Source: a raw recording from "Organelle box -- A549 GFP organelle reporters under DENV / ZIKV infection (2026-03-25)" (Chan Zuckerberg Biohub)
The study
Live human A549 lung adenocarcinoma cells, each well carrying one of five GFP-tagged organelle markers, were imaged in 3D on a spinning-disk confocal every 6 h under dengue infection, Zika infection or no infection (two control wells).

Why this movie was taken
It is one of 9 fields of dengue well C4 with the SLC3A2 marker; 9 Zika fields (D4) and 17 uninfected fields (A4, B4) allow comparison. It was not chosen for what it shows and may be uneventful. Left panel: GFP-tagged SLC3A2, marking the plasma membrane, as a maximum projection that may not span the full cell depth (gamma 0.7, fixed contrast, brightest parts can saturate). Right panel: the same field in label-free phase reconstructed from brightfield, one plane. Scale 0.353 µm per pixel. Only 4 frames, at 0, 6, 12 and 18 h after the first; filming began a few hours after virus was added, exact delay and dose not given. No channel reports which cells are infected. Cells can move, divide or detach unseen between frames. Bleaching, drift and focus are uncorrected. Fields of one well may overlap and are not independent replicates.

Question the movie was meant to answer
Do the SLC3A2 signal, cell shape, cell number or phase appearance change over 18 h in the dengue-infected well, and would any change differ from uninfected or Zika-infected wells?

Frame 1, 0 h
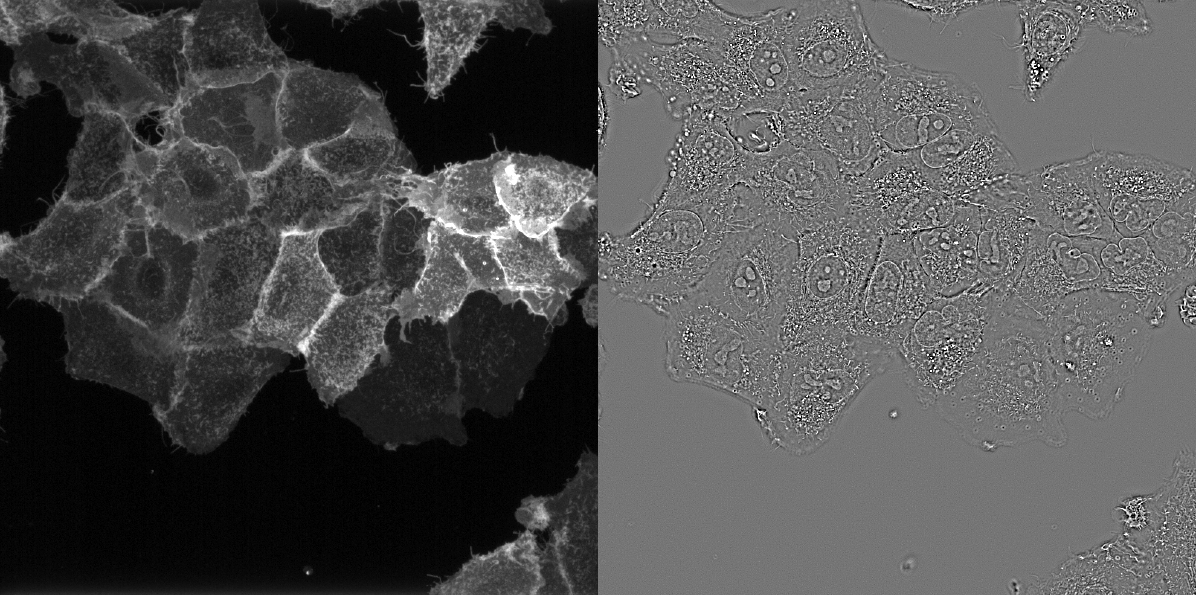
A549 cells, an epithelial line from human lung carcinoma, grow here as a cohesive island with open space around it. SLC3A2 (CD98 heavy chain) is a single-pass membrane glycoprotein that carries amino-acid transporters such as LAT1 to the cell surface and also binds β1 integrins, so it links nutrient uptake to adhesion. Dengue virus is known to enter by endocytosis, replicate on ER membranes and leave through the secretory pathway. Any effect on this marker would therefore probably be indirect, through protein synthesis, trafficking, stress or loss of adhesion.

At this first time point the cells look spread and intact. SLC3A2 outlines their borders, fine filopodia and a dense mottling that is probably microvilli and small folds on the upper surface. Contacts shine partly because two membranes meet there and are seen edge-on, so they need not be enriched in the protein. Neighbours differ severalfold in signal: a bright cluster abuts two broad, very dim cells at the island's margin. This probably reflects unequal tagged-protein expression, and cannot identify infected cells. Phase shows smooth-edged nuclei with prominent nucleoli and granular cytoplasm, with only a few compact, rounded bodies. The island shows no widespread cytopathic damage, as expected a few hours after virus addition.

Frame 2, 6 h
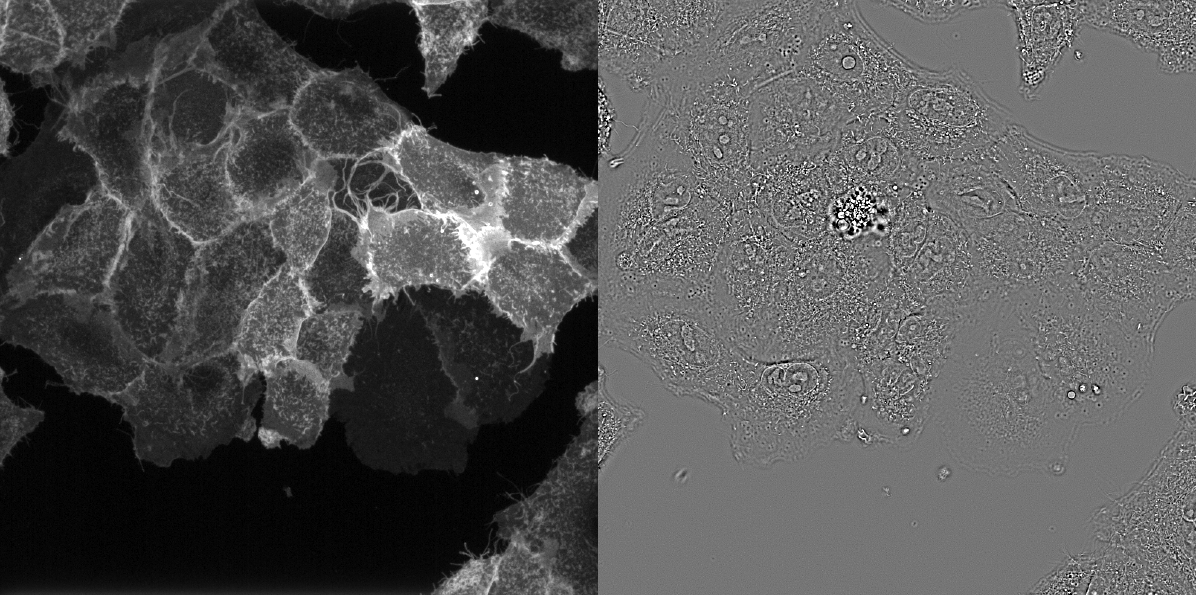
The island is remodelling and spreading rather than breaking down: over 6 h its cells have changed neighbours and reshaped but stay mostly spread and in contact, and cells now cover about 69% of the field against 59% before. A small gap between cells, strung with SLC3A2-positive strands at 0 h, has closed as its neighbours spread over it. Where bright cells meet dim neighbours, a web of long, curved SLC3A2-positive processes now reaches from the bright cells across a dim cell. They are probably retraction fibres left as cells moved apart, or long filopodia; shorter strands already bridged this spot at 0 h. The plump bright cell that overlapped its neighbours is no longer distinct, and the bright group looks flatter. Surface mottling includes short rods, supporting microvilli.

Phase shows one new compact, granular, refractile mass in the island, about 19 µm across, with no SLC3A2 outline of its own. It is probably a dying cell or debris, perhaps lying outside the projected depth. One such body is not evidence of dengue damage. SLC3A2 shows no general loss: median signal over the cells is unchanged. The softer phase texture is probably focus, because uninfected fields soften at the same time point.

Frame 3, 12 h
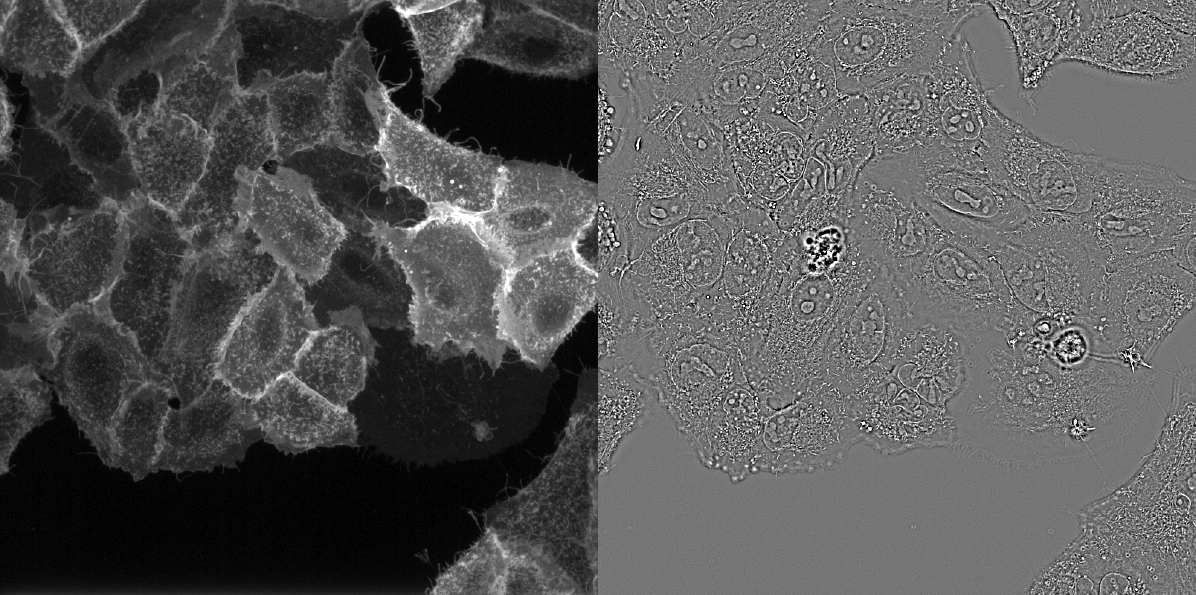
The island keeps rearranging through migration and spreading, with most cells still flat and joined. The bright cells have pushed roughly 20 µm over the dim margin, ending in ruffled, spiky edges that suggest active protrusion. The dense web between bright and dim neighbours has thinned to a few slender, curled strands. That transience fits retraction fibres or long filopodia, but 6 h steps cannot separate them. Dark nuclear ovals, seen earlier only in dimmer cells, now show in bright cells too, one ringed by SLC3A2, perhaps a perinuclear secretory pool exposed by flattening or a different sampled depth.

Only one of the two dim marginal cells is still clear. Over this area, phase shows a new rounded, refractile body and spiky fragments, one of them SLC3A2-positive. The second cell may have died, been covered or moved away; the debris could also have landed from elsewhere. A granular mass like the earlier one persists, more compact, but about 18 µm from its earlier place and now beside a nucleus, so it is probably carried by or resting on moving cells. Sharper nuclei and nucleoli support focus as the cause of the earlier soft phase. Such local debris, without general SLC3A2 loss, is not specific to dengue.

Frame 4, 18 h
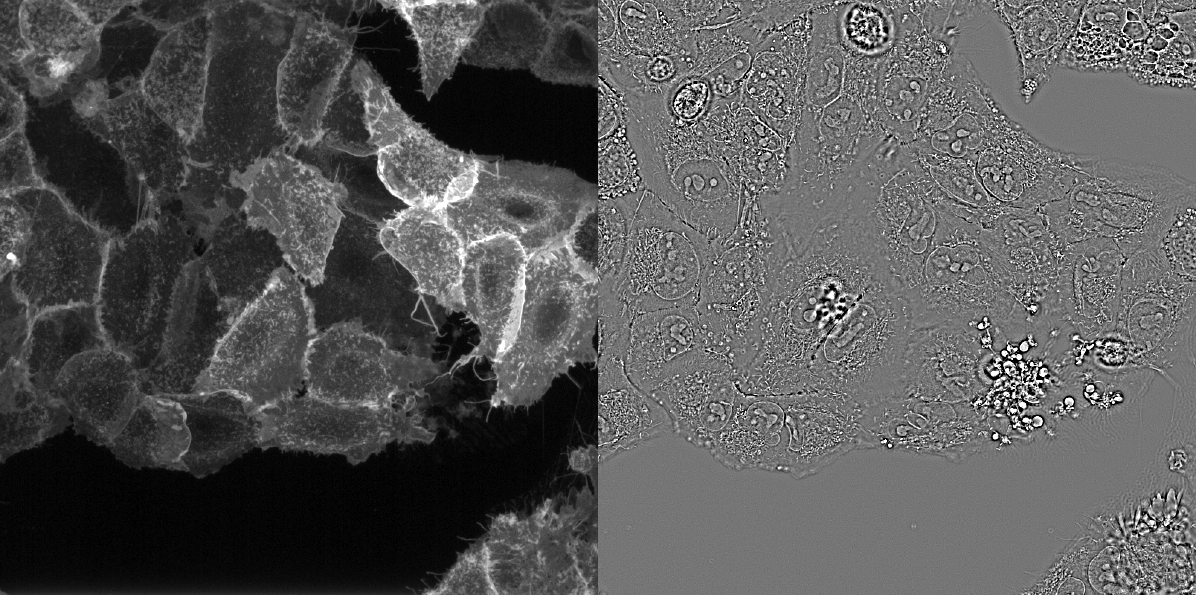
The island's most damaged spot is where one cell has probably died. The broad, very dim marginal cell present at 12 h is gone, and where its nucleus lay phase shows a cluster of small, round, refractile bodies, like the blebs and fragments of an apoptotic cell. Faint SLC3A2-positive streaks remain on the substrate it covered, probably a footprint of retraction fibres. Rounding cells leave such fibres whether they detach or enter mitosis [PMC10165398], so it pulled in, but contraction or detachment under settled debris remains possible.

Its neighbours have responded unevenly. Bright cells have drawn back on one side of the gap, leaving curled SLC3A2-positive strands, while another bright cell reaches further out along the margin and cells opposite extend thin sheets toward the gap. Two narrower cells stand where one broad bright cell lay, so it may have divided unseen, or a neighbour moved in. Across the open space, the separate group has pulled back by roughly 10 µm, leaving retraction fibres and a thick, ridged edge in phase.

Rounded bodies up to about 16 µm across have appeared elsewhere, two with strong SLC3A2 signal; they could be mitotic or dying cells. Two adjoining cells are strongly vacuolated, with vacuoles up to about 7 µm; cells there at 12 h were not. Dengue could contribute, but infection is unmarked. Surviving cells keep their SLC3A2 outlines and microvilli, so there is no general loss by 18 h.

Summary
A549 cells stay joined as an epithelial island while remaining motile. SLC3A2, the CD98 heavy chain, carries amino-acid transporters to the surface and partners with integrins, and here it outlines borders, protrusions and probable microvilli. At 0 h the cells are mostly flat and intact, with severalfold differences in signal. By 6 h neighbours have rearranged and spread, long SLC3A2-positive processes bridge bright and dim cells, and one compact granular mass has appeared in phase. By 12 h most of the bridges are gone, the bright cells have broadened over the dim margin, and rounded, spiky bodies lie there. By 18 h the last broad dim marginal cell has gone, leaving a faint SLC3A2 footprint and clustered refractile bodies, so it probably died, perhaps by apoptosis. Bright cells draw back on one side of the gap, another reaches along the margin, and cells opposite extend sheets toward it. Other rounded bodies and two vacuolated cells also appear. Division, death and migration cannot be fully separated at 6 h intervals.

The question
The movie answers partly. SLC3A2 shows no general loss: median signal over the cells changes by about 10% (slightly up) from 0 to 18 h, although exchange of cells and unequal expression would hide modest changes. Five comparison fields (three uninfected, one Zika, one other dengue) also show no general loss. Shape and neighbours change throughout, as they do in the uninfected fields, where dim and bright cells, rounded cells, strands and scattered debris also occur. Cell number was not counted, but cell cover rises from 59% to 76% by 12 h and then stops (74% at 18 h), while it keeps rising in all five comparison fields. Strongly refractile area at 18 h is also largest here, and from 12 to 18 h it rises in the three virus-exposed fields but not in the three uninfected ones. This measure mixes fragments, rounded cells, vacuolated cells and thick edges, and phase sharpness varies. The three uninfected fields showed no comparable fragment cluster or large-vacuole cells, but the Zika field already had a vacuolated cell at 0 h. These are hints, not a dengue effect: the fields are few, they started at different densities, and infected cells are unmarked. In other work, low-dose Zika did not reduce the confluency of wild-type A549 cells over 6 days [PMC7349056].

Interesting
1. The marginal cell that probably died was very dim from 0 h, a quarter to a third of the field median. The two vacuolated cells at 18 h are about half the median, but cells at that place were nearer normal at 12 h. Low signal could mark stressed or infected cells, or simply weak tagged-protein expression; very dim cells are also common in uninfected wells. Confidence in a link is low. Test: track many cells with viral-antigen staining, a death reporter and total CD98 staining, in infected and control wells.

2. The vacuolation could be swollen endosomes or macropinosomes, ER-derived vacuoles, or general degeneration. Zika is reported to produce ER-derived vacuoles in several cell types [PMC7697661], but whether that applies to dengue here is a guess. The vacuoles are clear in phase; their cause is unknown. Test: label ER, endosomes and viral double-stranded RNA, and add fluid-phase dextran.

3. A central granular mass is present from 6 to 18 h, moving about 20 µm per interval, compacting and then loosening, while cells around it stay spread. Neighbours may be carrying or engulfing a corpse, or debris may merely rest on top. Confidence is low, and it may not be the same body throughout. Test: 3D imaging every few minutes with a pH-sensitive corpse label and an apoptosis marker.

